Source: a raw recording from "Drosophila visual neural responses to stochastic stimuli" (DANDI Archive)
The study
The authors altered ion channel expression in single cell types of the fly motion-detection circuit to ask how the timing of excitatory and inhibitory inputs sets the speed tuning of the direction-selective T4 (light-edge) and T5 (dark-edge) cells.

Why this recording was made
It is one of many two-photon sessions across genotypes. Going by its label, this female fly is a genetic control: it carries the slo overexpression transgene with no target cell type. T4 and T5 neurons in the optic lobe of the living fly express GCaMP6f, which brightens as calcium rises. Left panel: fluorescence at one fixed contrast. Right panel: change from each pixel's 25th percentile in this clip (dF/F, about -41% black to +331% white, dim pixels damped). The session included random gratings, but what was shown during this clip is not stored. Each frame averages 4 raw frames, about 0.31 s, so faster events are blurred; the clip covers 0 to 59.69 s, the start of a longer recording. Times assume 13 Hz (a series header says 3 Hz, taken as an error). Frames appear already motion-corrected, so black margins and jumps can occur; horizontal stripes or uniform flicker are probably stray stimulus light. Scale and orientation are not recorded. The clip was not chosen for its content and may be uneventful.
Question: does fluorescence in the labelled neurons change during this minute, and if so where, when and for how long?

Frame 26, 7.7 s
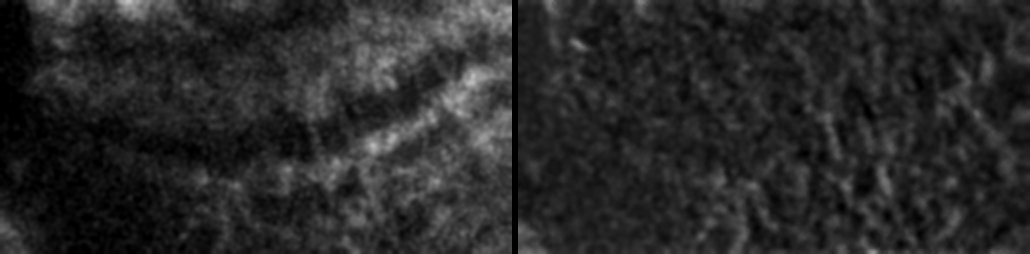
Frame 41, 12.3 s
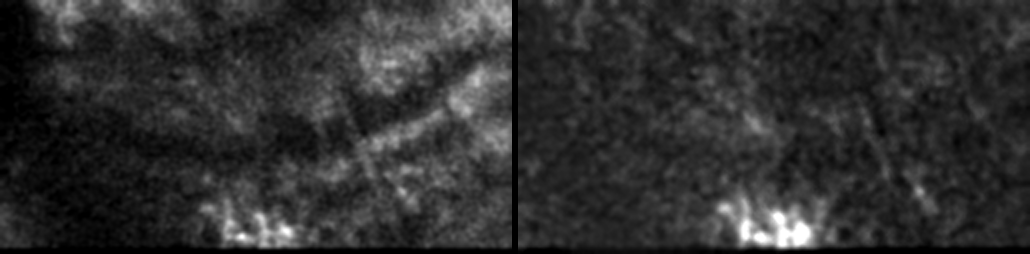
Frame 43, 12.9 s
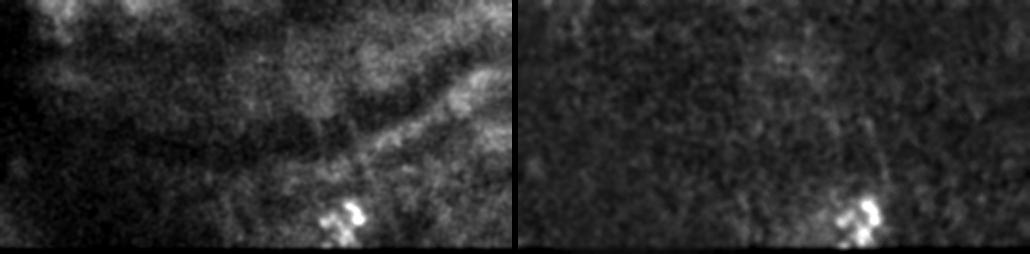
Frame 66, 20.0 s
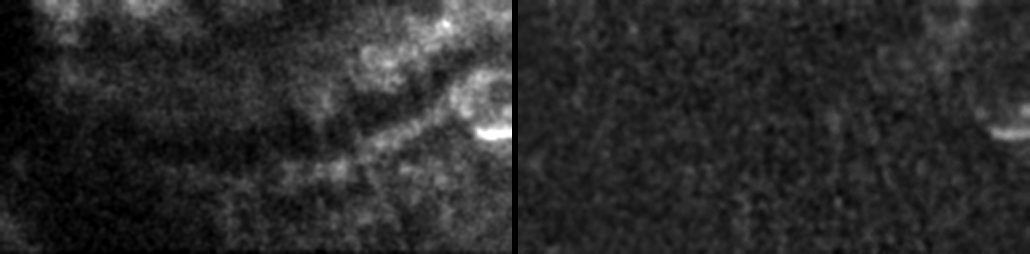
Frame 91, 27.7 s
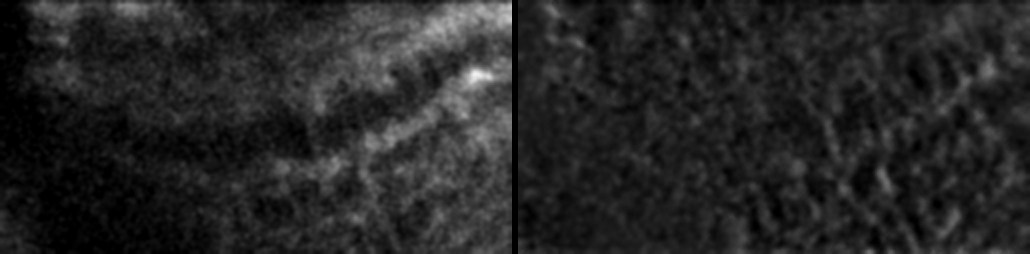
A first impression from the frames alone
The 'unmatched' local responses may fall on the same schedule as the four sweeps, with a slot about every 4.1 s. Seen: sweep onsets repeat after 12.3 s (11.4 to 23.7 s, and 34.2 to 46.5 s). The events treated as separate also space out regularly. One set starts near 28.0, 40.3 and 52.0-52.6 s. Another is near 7.4-8.3, 20.0-20.6, 32.0, 43.7-44.3 and 56.6-57.5 s. Pooled with the sweeps, most activity lies near a slot of about one third of 12.3 s. Inference: the scattered responses, including those at 28 and 52-54.5 s that other control flies do not share, may be weaker answers to other stimulus epochs that suit only part of this fly's map, rather than spontaneous or behaviour-linked activity. Caution: the pattern was found after the fact, several members are weak or mixed with movement, the slot near 15.7 s is empty, and the band waves start about 2 s early relative to it.

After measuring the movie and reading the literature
Fly responses follow light and dark sweeps
In six of six flies, bright waves cross the motion-detecting neurons on a shared programme with about 12.2 s between paired sweeps; the smaller flashes of this one fly look regular at about 4.1 s, but none of the five other flies shows that rhythm, so it is not established.

The tests that could settle this, the full recording and the stimulus log, could not be run. The replication test could, and went against the claim: none of five other flies shows a 4.1 s rhythm in its non-sweep activity.

T4 and T5 cells form a map of the visual world, so a moving edge should light them in sequence (established). The first reader proposed that this fly's scattered flashes share a 4.1 s clock with its four waves.

The waves are real and ordinary. They pass mid-field at 12.10, 24.31, 35.08 and 47.28 s, the last two reversed. Six of six flies show them, 23 of 24 in the expected direction, with 12.1-13.2 s within pairs. A shared stimulus is the sensible cause. Background light also steps up and down: brighter after the first and third waves in five of six movies, uniformly across tissue in one and nearly so in two. In this movie most tissue runs the other way, and only its darkest areas follow. Light edges driving T4 and dark edges driving T5 is therefore an inference.

Five of the reader's eight local times pass an objective threshold. Their regularity in this fly is suggestive: three of six thresholds give p<0.02 and rise-weighting p=0.006-0.008. But three thresholds miss significance, a free search over periods gives p=0.136, 24.3 s fits about as well, and the slots near 15.5, 40.1 and 48.3 s are almost empty. Two pairs, 20.0/44.3 and 28.0/52.0 s, are each about 24 s apart, so much of the pattern may be one repeat of a light-dark pair. Wave timing also depends on when an edge reaches this part of the eye map, so it need not mark a clock.

The 28 and 52 s events fall in the inferred dark phase and overlap in place (r=0.55; 0.34 from the few motion-free frames). One other fly, rec_15982768, repeats a patch in both windows (r=0.80). Three others do not and one was untestable. Pre-motion frames match poorly (r=0.25). Movement-linked and spontaneous origins are as likely.

Could processing produce it? Averaging to 0.31 s cannot create a 4 s or 12 s rhythm. Registration shifts can and probably did add signal at 8 and 30-33 s. The 25th-percentile baseline does not set event times. The one-minute excerpt is the serious limit: barely two 24.3 s cycles.

The nearest paper opened, PMC8769539, uses bright and dark edges to identify T4/T5 terminals. The source paper could not be opened. Nothing about the sweeps is new; the 4.1 s schedule remains unproven.

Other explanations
(1) True 4.1 s slot: FOR, three of six onset thresholds p<0.02 and rise-weighted p=0.006-0.008 in main; AGAINST, 0 of 5 other flies, period chosen from the same minute, free-search p=0.136, empty slots, reverse waves about 2 s off. 25%. For the 28 and 52 s events: (2) movement or behaviour-linked: FOR, large shift at 28.9-34 s, small jump at 52-54 s, and the 52 s pattern also matches 30.5-32.5 s motion frames (r=0.47); AGAINST, puncta precede the 28 s shift. 35%. (3) Spontaneous: FOR, 3 of 5 other flies show no matching pair and no light step near 28 or 52 s is seen in the cleanest movie; AGAINST, same-place recurrence in two flies. 30%. (4) Registration or motion artefact alone: unlikely for 20, 52 and 56.6 s; likely for much of 30-33 s and 8 s. (5) Responses at each edge start (about 8.5, 20.5, 32.7, 44.8, 57 s), a 12.15 s alternative: FOR, 8.3-8.9 s onsets in 3 of 5 others, 8.3-vs-57 s pattern r=0.51-0.62 in 4 of 5 others, above each movie's own 95th percentile; AGAINST, 0.30 in main (below its 0.38), -0.15 in rec_15982247, main's 20/32/44/57 s events do not share one place, and main's 12.15 s non-sweep test is p=0.12.

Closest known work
Nearest: PMC8769539 (opened): GCaMP6f in T4/T5 axon terminals, full-contrast bright or dark edges at 20 deg/s in four or eight directions, four-direction set used to identify terminals, retinotopic maps. Same: cells, sensor, type of stimulus. Differs: another lab, pseudo-random order, no 12.2 s schedule or dark-phase local events in the passages read. Left as new: nothing for the sweeps; at most the unproven dark-phase events in 2 flies. PMC7069908 (review, opened): T4 responds to ON edges, T5 to OFF edges, four directions in four layers. PMC5047565 (opened): topographic T4/T5 terminal maps for gratings. PMC6823504 (opened): Mi1 imaging at about 13 Hz; no T4/T5 edge programme in the passages read. PMC5737883 (opened): one passage returned, not informative. PMC3012687 (not opened, abstract only): intrinsic fly brain activity, field potentials.

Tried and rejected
The reader's R=0.93 was discounted as hand-picked. My first single-threshold onset test (p=0.15) was too favourable to the null: other thresholds reach p=0.004, so the main-movie result is called suggestive, not absent. Main's 6.15 s fit to non-sweep onsets gave p=0.041 at a fixed period, but p=0.77 over all periods. Main's non-sweep correlation with other flies, r=0.32, p=0.05, is too weak to identify single events; leave-one-out was strong in 3 of 5 others (r=0.48-0.55). rec_15983081 has r=0.31 between the 28 and 52 s windows (top 3.6%) but zero active tiles, so it was not counted. A single dark-pixel trace in main was contaminated (r=0.35). An earlier background figure of +6.6 to +8.0 is replaced by the a check values.

